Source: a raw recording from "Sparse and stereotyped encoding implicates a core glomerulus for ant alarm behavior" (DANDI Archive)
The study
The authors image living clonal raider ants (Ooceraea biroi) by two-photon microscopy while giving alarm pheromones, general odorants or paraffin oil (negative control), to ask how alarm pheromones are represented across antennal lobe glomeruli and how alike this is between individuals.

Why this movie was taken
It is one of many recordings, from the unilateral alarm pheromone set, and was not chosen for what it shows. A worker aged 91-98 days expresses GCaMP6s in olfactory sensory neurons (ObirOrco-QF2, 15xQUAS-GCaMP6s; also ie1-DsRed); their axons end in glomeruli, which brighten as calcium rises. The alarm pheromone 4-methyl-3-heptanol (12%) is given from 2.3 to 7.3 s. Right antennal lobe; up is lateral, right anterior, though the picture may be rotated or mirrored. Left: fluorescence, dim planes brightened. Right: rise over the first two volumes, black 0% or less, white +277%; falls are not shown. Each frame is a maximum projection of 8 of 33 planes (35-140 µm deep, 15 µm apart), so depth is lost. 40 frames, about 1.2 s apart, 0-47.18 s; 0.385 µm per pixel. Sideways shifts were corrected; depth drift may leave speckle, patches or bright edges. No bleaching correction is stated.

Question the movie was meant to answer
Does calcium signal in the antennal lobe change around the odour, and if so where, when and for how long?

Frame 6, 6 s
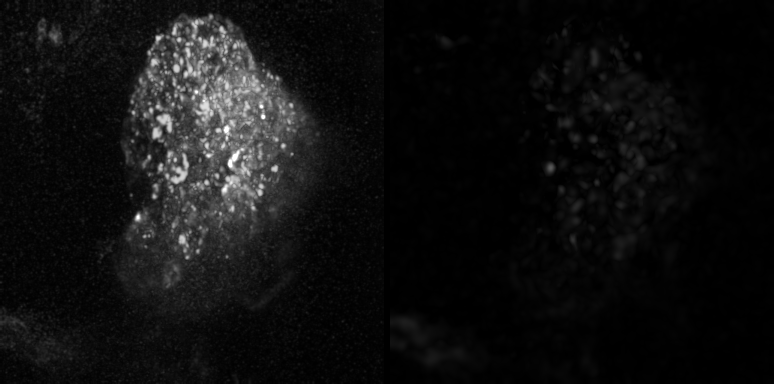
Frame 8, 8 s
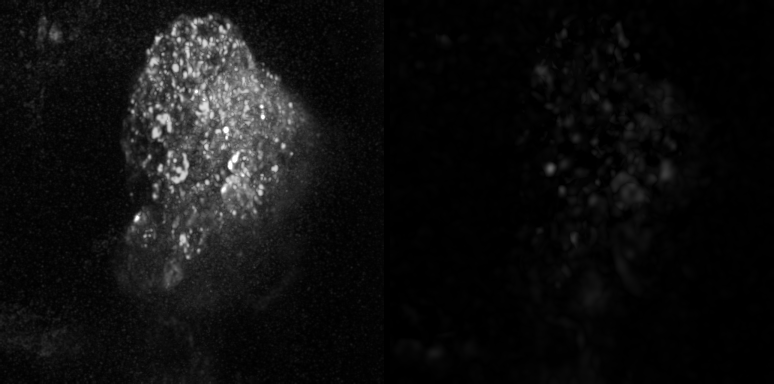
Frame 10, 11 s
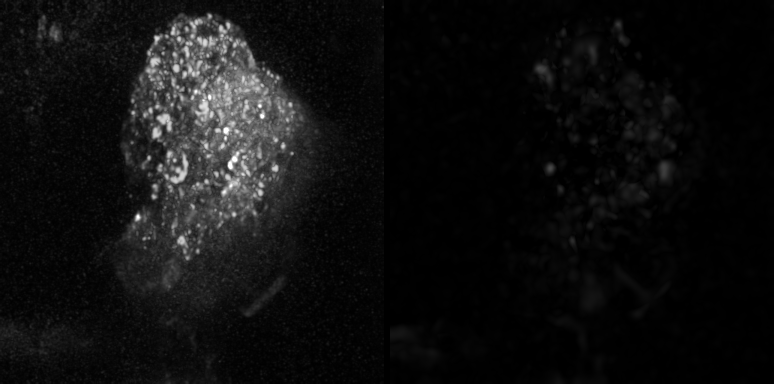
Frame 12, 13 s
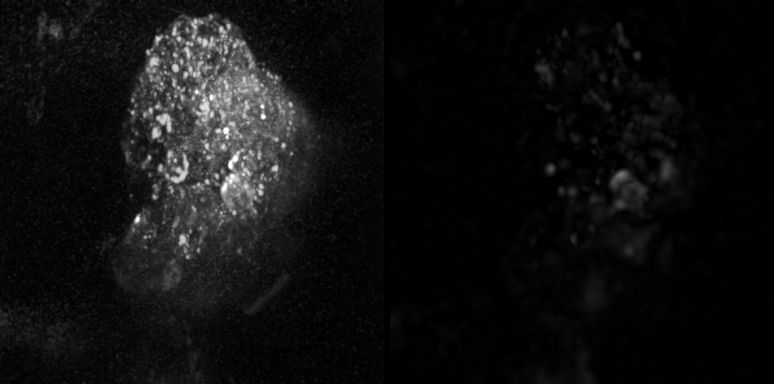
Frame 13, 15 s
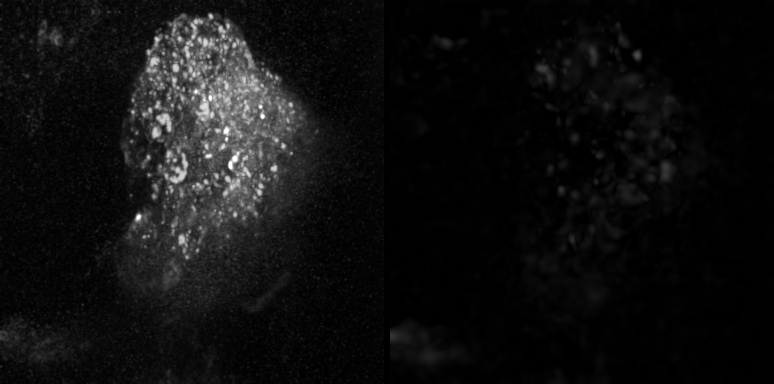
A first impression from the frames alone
A smooth, odour-timed rise at one site outlasts the 5 s pulse by more than 20 s. Seen: the site brightens from 6-8 s, holds near 50% until about 27 s despite repeated tissue shifts, and declines to about 15-17%. The notes report a matching course in another trial of this pheromone in the same ant. Known: GCaMP6s decay alone is far too fast to give a 20 s plateau. Inference: lingering pheromone at the sensilla, slow receptor-Orco deactivation, or persistent firing in one receptor class. A response to the air switch, or a lasting local shift, is not excluded.

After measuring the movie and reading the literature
An ant smell response outlasts its odour pulse
In one ant, a small spot in the brain's smell centre brightened about when a 5-second puff of alarm pheromone should arrive and stayed bright for some 25 seconds or more in both trials of that scent that could be opened, but lingering scent could explain this and other ants also show long responses.

What could not be tested comes first: no paraffin oil trial, single-plane trace or measurement of odour clearance was available.

Sensory neurons sharing a receptor end in one glomerulus, so the time a glomerulus stays bright reports how long those axons hold calcium. The first reader saw one anterior patch brighten with the pheromone and stay bright well past the pulse. That is there. The patch measures 6.9 by 4.2 µm. It steps from about 13% to 32% at 7.3 s and 46% at 8.5 s, averages 48% until about 25 s, and falls to 13-14% by the end, a half-width of about 27 s. Its surround stays low and its shape is constant while bright.

In the one further trial of this odour in the same ant, so 2 of 2, a spot rises in the same frames (r=0.85) and decays more slowly. Whether it is the same glomerulus needs care. Visible landmarks move up 7-8 pixels between trials, but the spot moves down 6; the predicted place shows only 9%. A second, dimmer unit with the same onset moves with the spot, and their separation holds within about 2 pixels. A layer moving differently from the landmarks would do this, so identity is likely but unproven. One trial of another pheromone, at a lower dose, lacks the step near the expected place, a weak control.

Projection could mislead: the right panel takes the largest rise over 8 planes. The stable profile argues against a hand-over between planes, and the left panel brightens too, though not clearly in a small mask. In the main movie the trace partly follows image similarity to baseline (r=0.49 to 0.73), so some decline may be focus drift; in the second trial it hardly does. Similar steps also occur at other times in several movies.

The rise begins near the nominal end of the pulse. The follow-up paper's valve delay and pre-response frames suggest that odour arrives late, making the overstay about 17-24 s (inference).

Persistence is not special to this site: 3 of 3 other ants have sites with half-widths of 6-22 s, and six sites in one trial half-decay between 17 and 33 s. Lingering odour read by receptors of different sensitivity, slow receptor termination and slow axonal calcium remain untested.

The source could not be read. The nearest paper opened, PMC11265976, plots time courses from this dandiset at 48% and reports one slower decline in old ants. Flies show receptor-specific firing for minutes. What is new is one more example, in one ant, with its cause open.

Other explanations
1. Lasting local depth shift (about 10%). For: main-trace correlation with image similarity to baseline, 0.49 (frames 8-26) and 0.73 (8-40); site displaced against the landmarks between trials. Against: same onset in 2 of 2 trials; r=-0.04 in the second trial (frames 8-26; 0.33 for frames 8-40); stable centroid and profile; no complementary dark edge. Needs a single-plane trace.
2. Air-switch or mechanical response (about 7%). Against: absent in 1 of 1 other-odour trial, weakly matched; the follow-up confirmed constant baseline with paraffin oil in its own ants, applied here by inference. No paraffin movie.
3. Odour lingering at the antenna: leading account of the duration. Many sites in all three other ants outlast the pulse; strong odours prolong fly sensory firing, with lingering odour left open.
4. Slow receptor termination: fly precedent, receptor-specific and lasting minutes; no direct evidence here.
5. GCaMP6s decay alone: unlikely to hold a flat plateau of about 20 s (established knowledge).
6. Display and processing. The largest dF/F over 8 planes is biased upwards and could hand over between planes; the constant profile and the left-panel rise argue against this as the cause but do not exclude it. No clipping at 57% of a 277% range; the trace varies frame to frame.
7. Two neighbouring glomeruli in the two trials, or a position fixed in the field: 13-14 px landmark mismatch for; preserved two-unit geometry against.

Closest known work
Nearest: PMC11265976 (opened). Same species, line, reporter and method; includes 4-methyl-3-heptanol (3% and 48%), time series and frames 6-40 area; reports slower decline of the 3-hexanone response in PG_b in old ants. Left as new: only the stated duration at one site at 12%, in one ant, 2 trials.
PMC4735300 (opened in passages): fly Or42b fires for minutes after a 0.5 s pulse of certain odorants, receptor-specifically. Same: response far outlasts the pulse. Differs: fly, spikes, mechanism tested.
PMC4994068 (opened in passages): high odour intensity prolongs fly sensory firing; lingering odour versus intracellular cascade left open. Differs: fly, one fruit odour, mainly voltage imaging and spikes.
PMC2841603 (opened in passages): Camponotus antennal lobe responses return over several seconds after a 1 s pulse, some with a prolonged tonic part. Differs: projection neurons, general odours.
PMC13733831 (opened, only 2,027 characters available): no match.

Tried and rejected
My first statement that the tissue was displaced by 7 px and that the site followed it was wrong in direction; local registration and a two-unit check replace it. Registering the step maps without the site failed (r=0.09), and a variability-map match was ambiguous (0.58 against 0.54). Other bright sites in the main movie, (160,168), (247,53), (238,192), are jittery. Cross-ant registration was dropped: fine-texture r 0.02-0.05. A sliding-time null found one site at the odour-time steps in the main movie and one in the second trial, but also one or two at later times in the main and other movies, for example one or two at frames 17-27 in rec_15991803; so uniqueness of the step time is not claimed. The ring site in the other-odour trial (222,144) persists to the end but overlies a bright baseline ring, so focus drift is not separable. The spot from 29 s at (175,42) is a separate event, not pursued.

